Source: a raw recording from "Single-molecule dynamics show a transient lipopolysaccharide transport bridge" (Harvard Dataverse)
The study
The authors film single dye-labelled subunits (LptA, B, C, D or E) of the machine that carries LPS from the inner to the outer membrane of bacteria (inferred to be live Escherichia coli), and compare strains and treatments.

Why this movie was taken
It is one of many recordings collected for tracking spots with and without an arabinose-inducible LptC-LptA fusion protein. This is the uninduced control, without arabinose. Yellow to white: labelled LptB, the cytoplasmic ATPase of the inner-membrane complex (subunit inferred from strain numbers; tag and dye unknown). Blue: cell bodies from one inverted phase-contrast still taken about 15 s earlier and repeated in every frame, so it cannot show change and may be offset. TIRF lights only the coverslip side of cells. 150 frames, 0.10 s apart, 0 to 15.2 s of a 41 s recording; no stimulus recorded. Spot-rich 30.7 µm crop, 0.080 µm per pixel, smoothed, background subtracted, fixed contrast with saturation; no bleach or drift correction. Spots can also vanish by bleaching, blinking or leaving the lit zone; some may be dye on the glass.

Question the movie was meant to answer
How does LptB move in these cells when the fusion is not induced, for comparison with induced cells?

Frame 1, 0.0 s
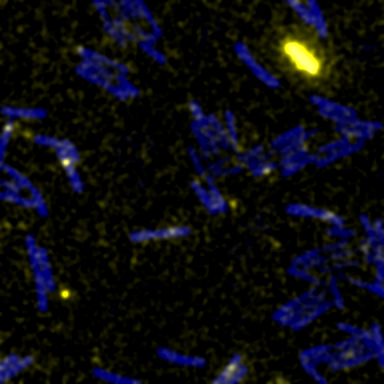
Lipopolysaccharide is made at the inner membrane and must cross the periplasm to reach the cell surface. In work on *E. coli*, two LptB ATPases sit beneath the membrane proteins LptF and LptG, and ATP hydrolysis drives LPS extraction from the membrane. LPS then passes through LptC and a periplasmic bridge of LptA to LptD and LptE in the outer membrane. An LptB subunit in an unbridged complex should diffuse along the inner membrane, whereas docking to the far less mobile outer-membrane part should hold it in place. Its motion may therefore report how often bridges form and break, and these uninduced cells set the baseline for cells making the LptC-LptA fusion.

At the start, only sparse labelled LptB is detectable: compact spots lie over the bent cells at left and the lower edge of the central cluster, fainter signal lies along an isolated rod, and most cells show no distinct spot. The sharp spot beside the left-hand rod may be dye on the glass or reflect cell-image offset. The saturated rod-shaped body lies over a short rod in the phase image; it is probably a heavily stained, perhaps damaged cell, unsuitable for single-molecule tracking. One frame cannot yet separate docked from diffusing LptB.

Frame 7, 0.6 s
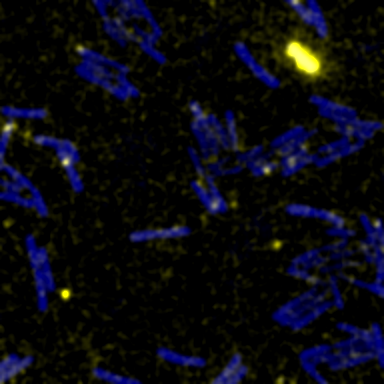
LptB already shows two behaviours: some molecules hold still while others are seen only briefly. The spots in the bent cell and at the lower edge of the central cluster keep their positions to within about 0.1 µm for 0.6 s. A complex diffusing freely in the inner membrane would probably wander a few tenths of a micrometre in that time, so these molecules are candidates for docking to the outer membrane through an LptA bridge. However, isolated spots on bare glass are just as still, including one that sharpens at 0.1 s far from any cell, so immobility alone does not prove docking. Their presence also makes adsorbed dye more likely for the spot beside the left-hand rod.

Elsewhere, a softer spot comes up within the central cluster at 0.5 s and persists, while signal in the cell at the lower edge peaks at 0.3 s and is gone by 0.6 s. Diffusion into and out of the lit zone, or blinking, could explain both. The isolated rod's faint spot gives way to diffuse signal, perhaps fast-moving LptB or autofluorescence.

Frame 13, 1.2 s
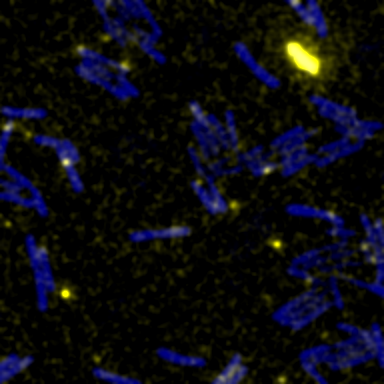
LptB keeps the same split over this interval, with a few molecules held and others passing through. The spots in the bent cell and at the lower edge of the central cluster have now stayed put for 1.2 s, which makes free membrane diffusion less likely for them. Docking through an LptA bridge would explain this, but spots on bare glass remain equally still.

Mobile LptB is the likelier reading in the cell at the lower edge of the field. Signal lost there by 0.6 s returns and peaks at 0.9 s, then seems to shift along the cell and spread by 1.2 s. Its return shows that the earlier loss did not exhaust that cell's labelled LptB, though different molecules or blinking could mimic the movement. The softer spot in the central cluster fades by 0.8 s, a brief spot in the bent cell's upper arm lasts about one frame, and another emerges in the upper-left cluster from 1.1 s. None of these can yet be called bridge formation or release.

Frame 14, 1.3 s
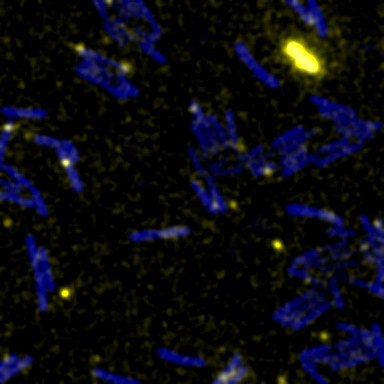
LptB shows no clear change of state in this single 0.1 s step. The molecules in the bent cell and at the lower edge of the central cluster remain in place. Small brightenings, at the upper pole of the central cluster and in the cell at the lower edge of the field, are no larger than earlier flicker and could be mobile LptB slowing or entering the lit zone, or simply photon noise. A faint spot also sharpens on bare glass, so a new spot need not be LptB docking.

The saturated body seems to shift by roughly 0.1 µm while the glass spots stay put, so stage drift is unlikely. It is probably a loosely attached cell jostled by thermal motion, though flicker at the edge of so saturated an object could look the same.

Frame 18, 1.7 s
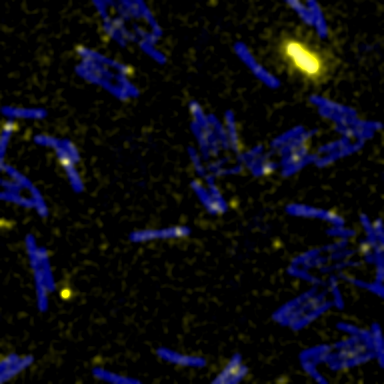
LptB in the isolated rod now looks briefly confined: the diffuse signal along the half nearer the central cluster gives way to a compact spot near that pole, emerging at 1.6 s and sharper at 1.7 s. A mobile molecule slowing, perhaps as its complex docks, would do this, but so would a molecule entering the lit zone. Two frames are too few to call it capture.

The molecules in the bent cell and at the lower edge of the central cluster still hold, now for 1.7 s. In the upper-left cluster, the spot present since 1.1 s creeps roughly 0.3 µm along the cell edge, more than the still molecules wander, suggesting slow or hindered diffusion rather than firm anchoring. Signal in the cell at the lower edge of the field fades at 1.4 s and is compact again by 1.7 s.

A stationary spot on bare glass meanwhile dims, recovers and dims again. Such flicker without movement, probably blinking, shows that a disappearing LptB spot need not mean bridge release.

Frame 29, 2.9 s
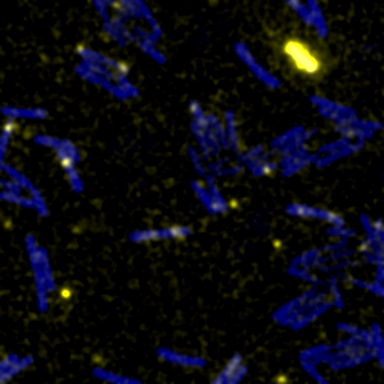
LptB in the isolated rod does not stay captured: the compact spot near the pole facing the central cluster gives way to diffuse signal by 1.9 s, and patchy spots reappear in both halves of the cell at 2.9 s. The confinement hinted at in the last note was therefore brief or not real. Mobile LptB repeatedly crossing the lit membrane fits better than stable docking, though blinking remains possible.

The molecules in the bent cell and at the lower edge of the central cluster still hold, now for 2.9 s. In the curved rod to the right of the central cluster, LptB creeps: a spot sharpens at 2.2 s in the half facing the cluster and moves about 0.4 µm along the cell by 2.9 s, slow or hindered diffusion rather than firm docking. A second, steady signal sits near that rod's bend. In the upper-left cluster, signal is lost from about 2.0 s and back by 2.4 s several tenths of a micrometre away; the gap prevents assigning this to one molecule. Just outside that cluster, another spot brightens and fades in place, much like blinking dye.

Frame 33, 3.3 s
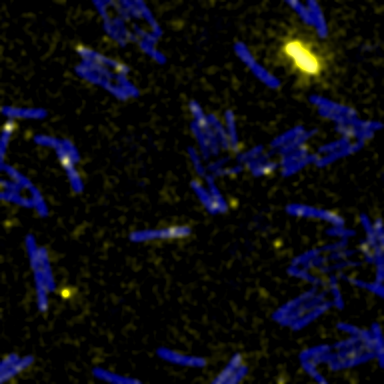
LptB in the isolated rod lingers within one region rather than crossing the whole cell. The signal in the far half is gone by 3.0 s, while that near the pole facing the central cluster persists throughout, blurring and elongating at 3.0 to 3.1 s, tightening at 3.2 s and weakening at 3.3 s. That tempers my last note: slow or hindered motion over a few tenths of a micrometre now fits as well as fast transit, though two overlapping molecules could also look this way.

The molecules in the bent cell and at the lower edge of the central cluster remain held, now for 3.3 s. The creeping spot in the curved rod disappears at 3.2 s and is only faintly back at 3.3 s, while the steady signal near the bend does no more than flicker. In the upper-left cluster, signal vanishes for about 0.2 s and returns about 0.3 µm away, probably from blinking or brief loss from the lit zone. New signal appears at the left-hand rod's pole in a single step at 3.1 s, but a similarly brief spot on bare glass cautions against reading this as bridge formation.

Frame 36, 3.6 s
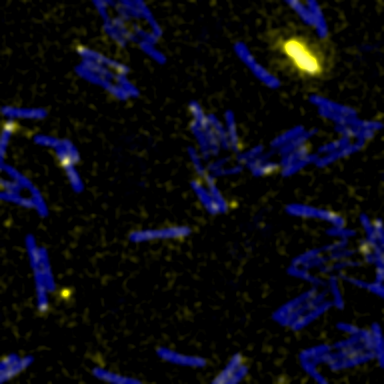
LptB again fails to stay confined in the isolated rod: the compact signal near the pole facing the central cluster is gone by 3.4 s, leaving diffuse signal through 3.6 s. Lasting about 0.7 s at most, it fits a transiently hindered molecule that moved off or left the lit zone, but bleaching or blinking would look the same. A still spot on bare glass lasts to 3.5 s and is missing at 3.6 s, so loss in a single step is no evidence of bridge release.

The molecule in the bent cell still holds, at 3.6 s. Along the lower edge of the central cluster, on the side toward the curved rod, a spot keeps its core and gains a tail about 0.6 µm long at 3.6 s, probably from a second LptB passing alongside. Signal at the left-hand rod's pole has now stayed put for 0.5 s, making it a new docking candidate, although confinement by the small polar cap could also limit its visible motion.

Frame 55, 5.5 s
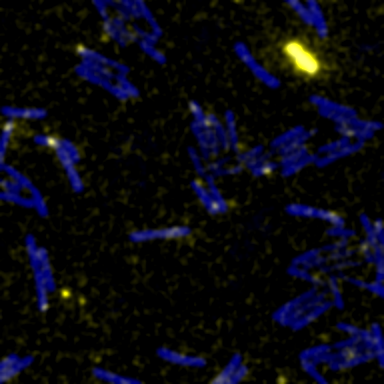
LptB in the bent cell loses most of its signal after a 5 s hold: its spot stays bright and in place through 5.0 s, then falls within about 0.2 s, leaving only a faint glow at the site. Bleaching or dimming of the main dye explains this as well as bridge breakage does, and the remaining light may come from a second dye there. Another spot appears about 2 µm away in the upper arm at 5.3 s, but it is probably not the same molecule released. A similar spot appeared there at 4.5 s while the held one was still bright, and crossing that distance in about 0.3 s would far outpace the roughly 0.1 to 0.4 µm²/s measured for other inner-membrane proteins (PMC4276291).

At the lower edge of the central cluster, LptB still holds at 5.5 s. It nearly doubles in brightness in place from about 3.9 to 4.3 s, perhaps because a second labelled LptB joined briefly. Toward the curved rod, the tail is gone by 3.9 s while the core stays, supporting a brief passer-by beside a confined molecule.

In the isolated rod, faint signal shows near the far pole at 4.5 s, but signal near the pole facing the cluster is present both then and at 5.2 s, so nothing shows a molecule crossing the cell. The left-hand rod's polar signal also persists.

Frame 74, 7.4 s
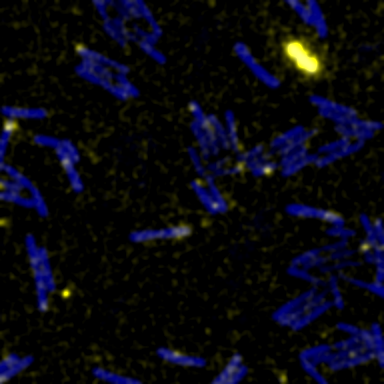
LptB has probably not left its holding site in the bent cell: the faint glow that remained there strengthens from 6.3 s into a compact spot, at about a third of the original brightness, and by 7.4 s it lies within about 0.1 µm of the original position. A dark or dim state, or a second dye at the same site, explains this more simply than release followed by new docking. In the upper arm, signal goes by 5.8 s and returns briefly at 6.8 and 7.2 s, about 0.5 µm away, more like passing LptB.

At the lower edge of the central cluster, LptB still holds, as does the molecule on the side toward the curved rod, through 7.4 s. Between them, signal appears at 6.1 s, is absent at 6.5 s, then sharpens about 1 µm away by 7.1 s and dims. A neighbouring cell shows a spot at 5.8 s that stretches and shifts about 0.5 µm by 6.1 s before disappearing, consistent with mobile LptB. The left-hand rod's polar spot dims from 6.3 to 7.2 s and then recovers in place, a reminder that resident signal can fade without leaving.

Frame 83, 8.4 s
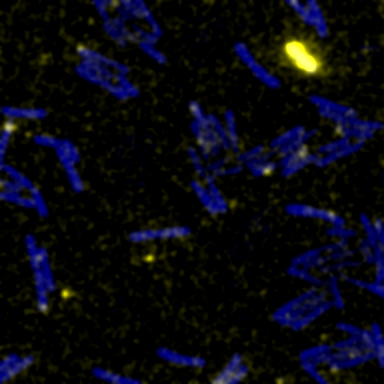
LptB at the lower edge of the central cluster moves before it is lost: after holding for about 7.6 s, it slides roughly 0.3 µm toward the cell pole by 7.9 s without dimming, then fades and is gone by 8.2 s. Motion followed by loss makes this a better candidate for release from an anchor than earlier losses in place, though a second LptB passing just as the resident bleached could look the same. On the side toward the curved rod, LptB dims at 8.1 s and recovers in place by 8.2 s, flicker that mimics loss without release, and it still holds. In the bent cell, the dimmer signal lasts to 8.3 s and is gone at 8.4 s, with no visible track.

The curved rod carries at least two labelled LptB: a spot emerges in the half facing the central cluster at 8.0 s while another remains near the bend, about 2.3 µm away, at 8.1 to 8.2 s. Reappearing signal can therefore be a different molecule. In the left-hand rod, LptB stays within about 0.3 µm at 7.5 to 7.9 s, then vanishes, perhaps a brief arrest, while the polar spot persists.

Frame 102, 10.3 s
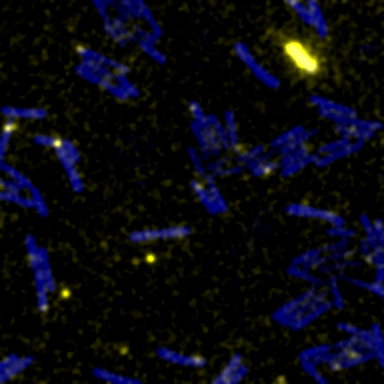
LptB travels along the bent cell's upper arm: a spot lingers near the tip from 9.5 to 9.7 s, then lies nearer the bend in each successive frame through 10.3 s. The unbroken path favours one molecule. It covers about 1.4 µm in 0.6 s, a long run in one direction, but its steps of about 0.2 µm per 0.1 s amount to roughly 0.3 µm²/s, within the range reported for other inner-membrane proteins (PMC4276291). LptB therefore need not have detached from LptF and LptG to move this way.

In the left-hand rod, LptB shows at one site at 8.7 s, is lost by 9.0 s and returns within about 0.2 µm from 9.5 s through 10.3 s. Repeated docking would look like this, but the bare-glass spot beside the isolated rod also vanishes at 9.7 s and returns in place, so blinking of a stationary molecule fits equally well.

On the central cluster's side toward the curved rod, LptB still holds. In the neighbouring cells, a compact spot bright at 9.4 to 9.7 s has faded by 10.0 s. The isolated rod shows diffuse signal, slightly stronger near the pole facing the cluster.

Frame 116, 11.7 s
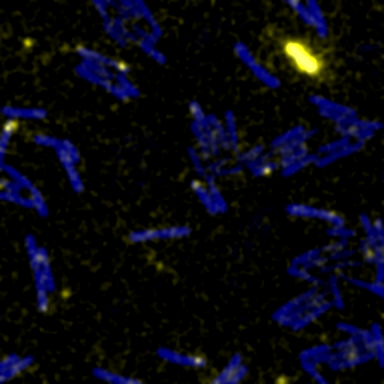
LptB in the bent cell's upper arm reverses direction. The spot near the bend lies about 0.3 µm back toward the tip at 10.5 s and a further 0.8 µm at 10.8 s, dimmer, then is gone at 10.9 s. Because it can be followed from frame to frame, random back-and-forth diffusion of one molecule fits well, at a pace an intact inner-membrane complex could reach.

LptB in the upper-left cluster appears at a cell edge by 10.4 s and stays nearby through 11.7 s, but it wanders over about 0.6 µm within that time, which points to hindered diffusion rather than firm docking. On the central cluster's side toward the curved rod, LptB still holds.

In the left-hand rod, signal sharpens at 10.5 s, is absent from 10.8 to 11.2 s and returns about 0.3 µm away by 11.6 s. That offset makes pure blinking in place a little less likely, and local mobility or different molecules more so. Both bare-glass spots near the rods dim over this interval, so fading alone still cannot indicate bridge release.

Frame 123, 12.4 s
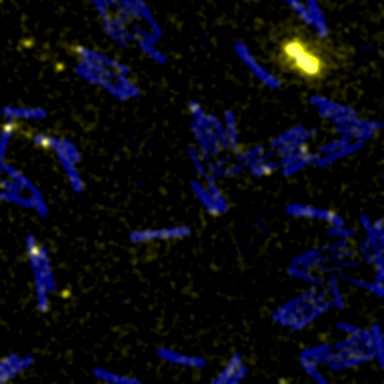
LptB in the bent cell's upper arm now lingers instead of shuttling. After the arm emptied at 10.9 s, a spot emerges near its tip at 12.0 s and stays within about 0.4 µm, sharpening through 12.4 s. Slowed or newly docked LptB would look like this, but 0.4 s is short, and confinement near the pole or a fresh molecule are alternatives.

The wandering LptB in the upper-left cluster fades almost in place from 12.0 s and is undetectable by 12.4 s, after nearly 2 s, so bleaching or exit from the lit zone fits as well as a change in binding. LptB in the left-hand rod shifts about 0.6 µm toward the pole opposite the persistent polar spot, further favouring local mobility over blinking in place.

In the lowest cells of the central cluster, signal disappears from one end by 12.0 s as another spot shows at the opposite end, within about 0.5 µm of where LptB was lost at 8 s. Some 2.5 µm in so short a time suggests two molecules. Toward the curved rod, LptB still holds.

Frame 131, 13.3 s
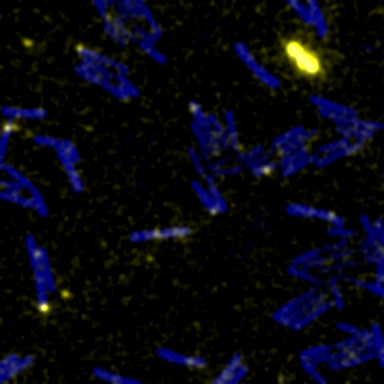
LptB's pause in the bent cell's upper arm proves short-lived. The molecule holds within about 0.2 µm through 12.9 s, dims slightly nearer the tip at 13.0 s and is gone by 13.1 s, after about 1 s. The small final shift may hint at release from a dock, but ordinary blinking or bleaching explains the loss too: a bright spot flashes on bare glass for only two frames, at 12.4 and 12.5 s.

In the left-hand rod, LptB reverses its earlier drift, moving about 0.7 µm back toward the polar spot between 12.5 and 12.9 s, then staying within about 0.3 µm until it weakens at 13.2 s. This is local back-and-forth motion rather than a dock. The polar spot, some 4.2 µm away, has already doubled in brightness at 13.1 s, while the first spot is still bright, and reaches about three times its usual level at 13.3 s. Transfer of one molecule is therefore ruled out; a second LptB may have reached the pole, or the resident recovered from a dim state.

In the lowest cells, the spot that appeared at the pole at 12.0 s still holds. LptB appears in the upper-left cluster only at 12.6 to 12.9 s, a likely passer-by. On the central cluster's side toward the curved rod it still holds. The isolated rod regains two patches at 13.3 s, too new to interpret.

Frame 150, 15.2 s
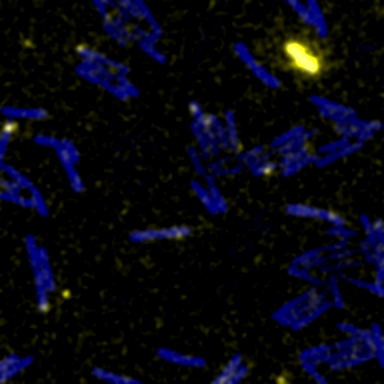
LptB again settles in the isolated rod only briefly. Signal stays near mid-cell from 13.3 to about 14.1 s, shows faintly a little farther along at 14.3 to 14.4 s, and a spot appears near the far pole at 14.9 s, about 1.2 µm from mid-cell, but is missing at 15.2 s. Mobile LptB with short pauses fits, although two molecules could produce the same sequence.

In the cells beyond the held site, toward the curved rod, a bright spot appears by 13.6 s, stays within about 0.2 µm at 13.9 s and is gone by 14.3 s, perhaps a short docking or a dye molecule landing briefly. In the lowest cells, the spot at the pole is lost after about 13.5 s and the opposite end lights up from 14.0 to 14.6 s, again too far apart for an obvious single molecule. New signal in the central cluster's upper part lingers from 14.4 s, too short to call docked.

The left-hand rod's polar spot peaks at 13.4 s, returns to its earlier level by 14.3 s and re-brightens at 14.9 s, all in place. A resident LptB changing brightness fits, and so do extra molecules joining and leaving.

Toward the curved rod, LptB has held for the whole 15.2 s. Signals in the bent cells at the field's left edge, at the corner of the upper-left cluster, at the upper pole of the central cluster and at the curved rod's bend have been just as steady, without fading or stepping, so such steady signal may not be single docked LptB. This uninduced baseline therefore mixes long holds with brief pauses and passages, but bleaching and blinking prevent reading hold times as bridge lifetimes.

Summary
LptB powers LPS extraction from the inner membrane. In other work, a bridge of LptA links its complex to the outer membrane. Docking should hold LptB still, while unbridged complexes should diffuse. These uninduced cells showed both behaviours throughout. In the bent cell, one LptB held brightly from 0 to 5.0 s, then dimmed sharply; weaker signal stayed at the same place until 8.3 s. At the lower edge of the central cluster, another held until about 7.6 s, then slid roughly 0.3 µm toward the cell pole before vanishing by 8.2 s.

Toward the curved rod, signal held in all 150 frames with no step or decline. It was not alone: the bent cells at the field's left edge (brighter still), the upper-left cluster, the upper pole of the central cluster and the curved rod's bend were equally steady.

Other LptB moved or paused briefly. In the bent cell's upper arm one spot could be followed about 1.4 µm toward the bend and most of the way back (9.5 to 10.8 s). In the left-hand rod, LptB came and went about six times within one region less than 1 µm long (7.5 to 14.4 s).

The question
The movie answers it partly. Without induction, LptB motion looks mixed: some sites hold for seconds, while other molecules linger for about 1 to 2 s or less, or pass through. Holds that end, in the bent cell and at the central cluster's lower edge, are the clearest candidates for docked single molecules; movement is clearest in the bent cell's upper arm, at roughly 0.3 µm²/s, within the range reported for other inner-membrane proteins (PMC4276291).

The movie cannot show that held LptB is bridged, or how long bridges last, because still spots on bare glass also blink and vanish. Molecule identity is uncertain across gaps, and this is a spot-rich crop of part of one recording. Steady cell-associated signals also occur in the two other uninduced and two induced recordings compared, so their presence alone does not reveal a fusion effect. That requires pooled tracks from many cells.

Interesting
Several cell-associated signals, mostly at poles, neither bleach nor move for 15 s. They could be LptB clusters, aggregates, very stable single dyes or autofluorescent material. Persistence is sure, cause unknown. If they are not single docked LptB, counting them would inflate the immobile fraction. Test with unlabelled cells, photobleaching steps and a control membrane protein. The left-hand rod's polar spot differs, since it switches on at 3.1 s and later brightens two- to fourfold in place.

LptB at the central cluster's lower edge moves before it is lost (7.7 to 8.1 s), as release from an anchor would look. Confidence is low, because it is one event of a few frames and a passing molecule could mimic it. Test by asking, over many tracks, whether motion precedes loss more often than in fixed cells, with LptD co-imaged.

Dim signal stays at the bent cell's site after the sharp drop (5.2 to 8.3 s). Two labelled LptB could sit there, since each complex carries two (PMC9972910), or one dye may have entered a dim state. Confidence is low. Test with photobleaching-step counts and blinking measured in fixed cells.

